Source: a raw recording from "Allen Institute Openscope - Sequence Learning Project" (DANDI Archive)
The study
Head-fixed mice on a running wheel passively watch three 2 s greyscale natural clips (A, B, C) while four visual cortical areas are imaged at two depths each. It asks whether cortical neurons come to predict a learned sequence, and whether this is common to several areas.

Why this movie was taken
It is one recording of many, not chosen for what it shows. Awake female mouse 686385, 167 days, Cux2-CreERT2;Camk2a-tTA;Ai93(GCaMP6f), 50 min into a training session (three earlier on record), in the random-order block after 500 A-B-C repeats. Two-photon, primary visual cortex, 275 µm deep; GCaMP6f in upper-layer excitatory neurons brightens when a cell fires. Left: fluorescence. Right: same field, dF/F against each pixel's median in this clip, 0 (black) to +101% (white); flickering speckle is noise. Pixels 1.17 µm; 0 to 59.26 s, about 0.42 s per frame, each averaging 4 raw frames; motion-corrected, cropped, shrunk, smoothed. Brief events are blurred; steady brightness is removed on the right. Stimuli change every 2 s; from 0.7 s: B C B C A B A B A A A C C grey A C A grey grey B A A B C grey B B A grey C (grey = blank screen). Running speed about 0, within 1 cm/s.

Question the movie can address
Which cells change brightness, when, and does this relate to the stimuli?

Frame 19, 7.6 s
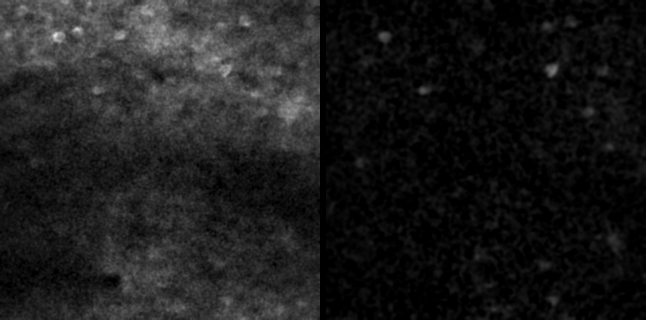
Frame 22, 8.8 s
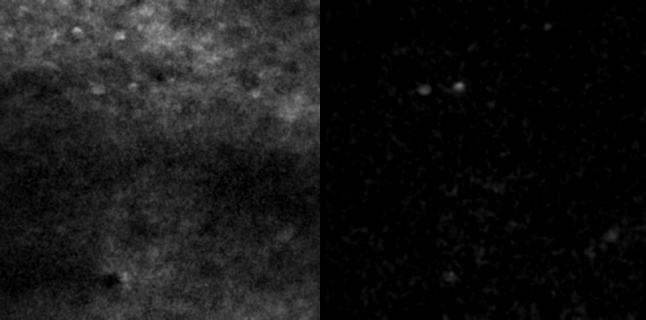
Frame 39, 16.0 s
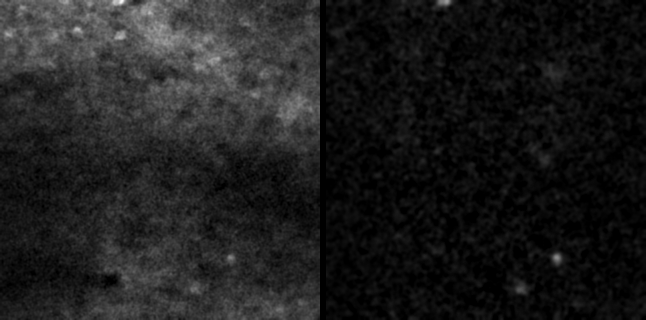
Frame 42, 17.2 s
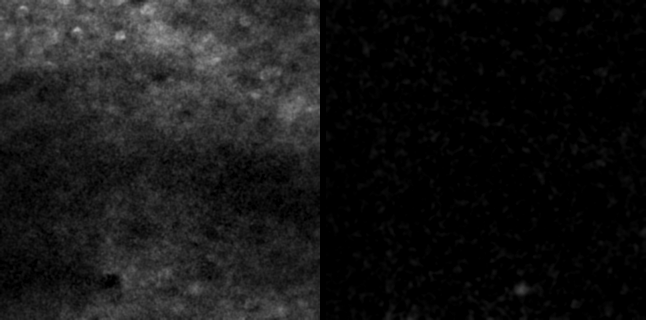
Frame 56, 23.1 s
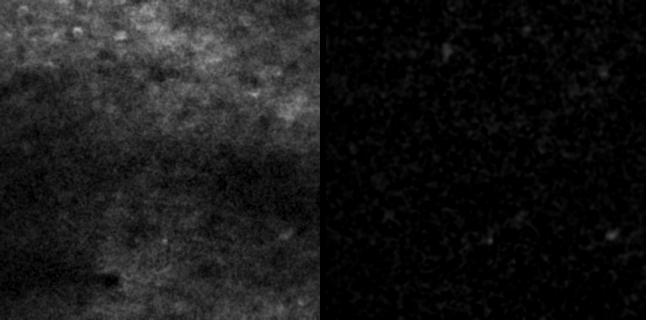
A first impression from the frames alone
Diffuse signal may follow clip phase: high about 1 s into B, low through the first part of A. Background dF/F on the contact sheets does not wander at random. It is raised 0.7-1.3 s into several Bs (1.7, 11.8, 16.0, 45.4, 51.7 s) and low 0.5-1.3 s into several As (17.2, 21.9, 33.6, 42.0, 43.3 s), recovering late in some (10.1, 18.5, 30.3 s). The notes treat these swings one at a time as neuropil or focus shifts. Clip-locked neuropil could mean that summed input to the area is more reliable than sparse somatic firing. A rival explanation the notes omit is clip luminance leaking into the detector, which would add a uniform offset and give the largest fractional change in dim regions. Exceptions (20.2 s dark late in A, 23.5 s high in C) and few repeats keep this tentative.

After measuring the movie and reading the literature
Background brain glow follows the film clips
Between the bright cells, the faint glow of a mouse's primary visual cortex rose by about 1-1.5% during film clip B (above its slow trend in 8 of 8 showings, and in 34 of 36 over four recordings from two mice) but not during clip A (3 of 31); this is probably the summed activity of fine nerve fibres, not screen light leaking into the detector.

First, what could not be tested: no pupil record, z-stack, clip luminance, calcium-insensitive control or untrained animal was supplied. The cause is therefore partly inferred, and nothing here bears on learning.

What is seen is firm. In this movie the cell-free background lies above its slow trend in 8 of 8 showings of B and 0 of 10 of A, from 0.6 s after onset. Over four V1 movies from two mice the counts are 34 of 36 and 3 of 31. Clip and phase explain a third of the background variance, more than any shuffle or circular shift typically gives. C rises as well here (6 of 7) but less dependably elsewhere (21 of 32). A is not an extra low: it is near grey level, although in one other V1 movie it exceeds grey (p 0.048).

Processing is unlikely to have made this. Averaging four raw frames only blurs timing, and the motion correction leaves shifts of about 0.1 pixel. The result survives without detrending, with never-clipped pixels, with the mask 8 pixels farther from cells, and from one half of the minute to the other. The excerpt is one minute per session; five further minutes were opened and all five show clip locking, weakly in PM.

The first reader's rival, screen light in the detector, predicts an equal change everywhere. Splitting each frame into a gain and an offset tests this directly, since uniform light cannot alter gain. Gain is clip-locked in 4 of 4 V1 movies and in PM. The LM movie goes the other way: its change is nearly uniform, its gain effect is weak, and image shifts there are clip-locked, so leak or motion may contribute in LM. Blood-volume occlusion also changes gain and has the right size; its published sign for gratings is a decrease, whereas B rises above grey. I put visually driven neuropil calcium at about 80% for V1.

The interpretation is only partly supported. 'Summed input' is not shown, because mean soma activity follows the background (0.61). 'More reliable than somata' I withdraw: the soma correction I used also abolishes the signal in neuropil spots, uncorrected somata are nearly as reliable in V1, and the order reverses in PM and LM.

The record does not mention the effect and no paper on the dataset was found. V1 neuropil responses to gratings (PMC5519560) and bulk calcium responses to natural movies (PMC7366664) are known. What remains is a replicated example with short clips, useful mainly as a warning that uncorrected V1 cell traces inherit it.

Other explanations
1. Screen light leaking into the detector. Predicts a uniform count change, no gain change, one waveform in every plane. Gain test against it in V1 and PM; PM waveform differs (correlation with V1 templates -0.02 to 0.44). For it: LM change is uniform over a more than twofold brightness range (slope 0.02, r 0.04), LM offset is clip-locked and positive in B 5/6, and the LM waveform matches one V1 movie (r 0.89). So an additive part is open in LM. Vessel lumen test uninformative (34% of values at display black). As main cause in V1: 3%.
2. Blood-volume occlusion. Multiplicative and 1-2% in size, so it passes the gain test. Needs a non-calcium fluorophore control, which cannot be run here. Published sign for gratings is a decrease (PMC12119086), whereas B rises above grey. 8%.
3. Axial or in-plane motion. In-plane SD about 0.1 px; image similarity not clip-locked in main (p 0.72), and removing both leaves r 0.34 of 0.37. Against my reading: in LM similarity and shifts are clip-locked (p 0.03-0.05) and removal cuts r from 0.52 to 0.40; similarity also in other6 (p 0.04), dx in PM (p 0.04). Axial test needs a z-stack: not possible. 5% in V1.
4. Clip-locked arousal or eye movement: pupil data not supplied; running about 0 in the main movie. 4%.
5. Cell light spilling into the mask: hardly weaker 8 px farther away; out-of-focus cells remain part of 'neuropil'.
6. Chance or selected frames: rejected by shuffles, halves and five movies.

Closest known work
Nearest: PMC5519560 (opened by passages). Layer 2/3 neuropil of mouse V1 responds to drifting gratings, coherently over about 200 µm and more reliably than adjacent cells. Same: area, layer, diffuse visual signal. Differs: gratings, OGB/GCaMP6s. Left as new: only that short natural clips drive it unequally, with a broadly repeated time course across sessions and two mice, and a different one in a single PM movie.
PMC7366664 (opened by passages): widefield calcium pixels respond reliably to repeated natural movies, strongest in V1, weaker in LM and PM, and are compared with movie motion energy. Already covers most of the natural-movie part; differs in method (widefield, not cell-masked two-photon).
PMC12119086 (opened by passages): haemodynamic occlusion in two-photon imaging; a rival.
PMC8397750 (abstract opening only, not opened): episodic V1 cell responses to natural movies.

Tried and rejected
'Neuropil more reliable than somata': withdrawn. Cell-sized neuropil spots beat corrected somata in V1 (medians 0.16, 0.34, 0.23, 0.39 against 0.03, 0.09, 0.05, 0.02), but the same 0.9 subtraction applied to neuropil spots also takes them to -0.03 to 0.04, so that comparison is biased. Against uncorrected somata the gap is small (0.09, 0.27, 0.22, 0.32), it reverses in PM (0.01 against 0.37) and LM (0.22 against 0.32), and in other4 mean soma activity is as reliable as the whole background (0.48 against 0.45).
Fixed-threshold cell mask: failed for other6, replaced. Previous-stimulus dependence: looked present for C but not properly controlled; not claimed. Vessel lumen leak test: spoiled by clipping.

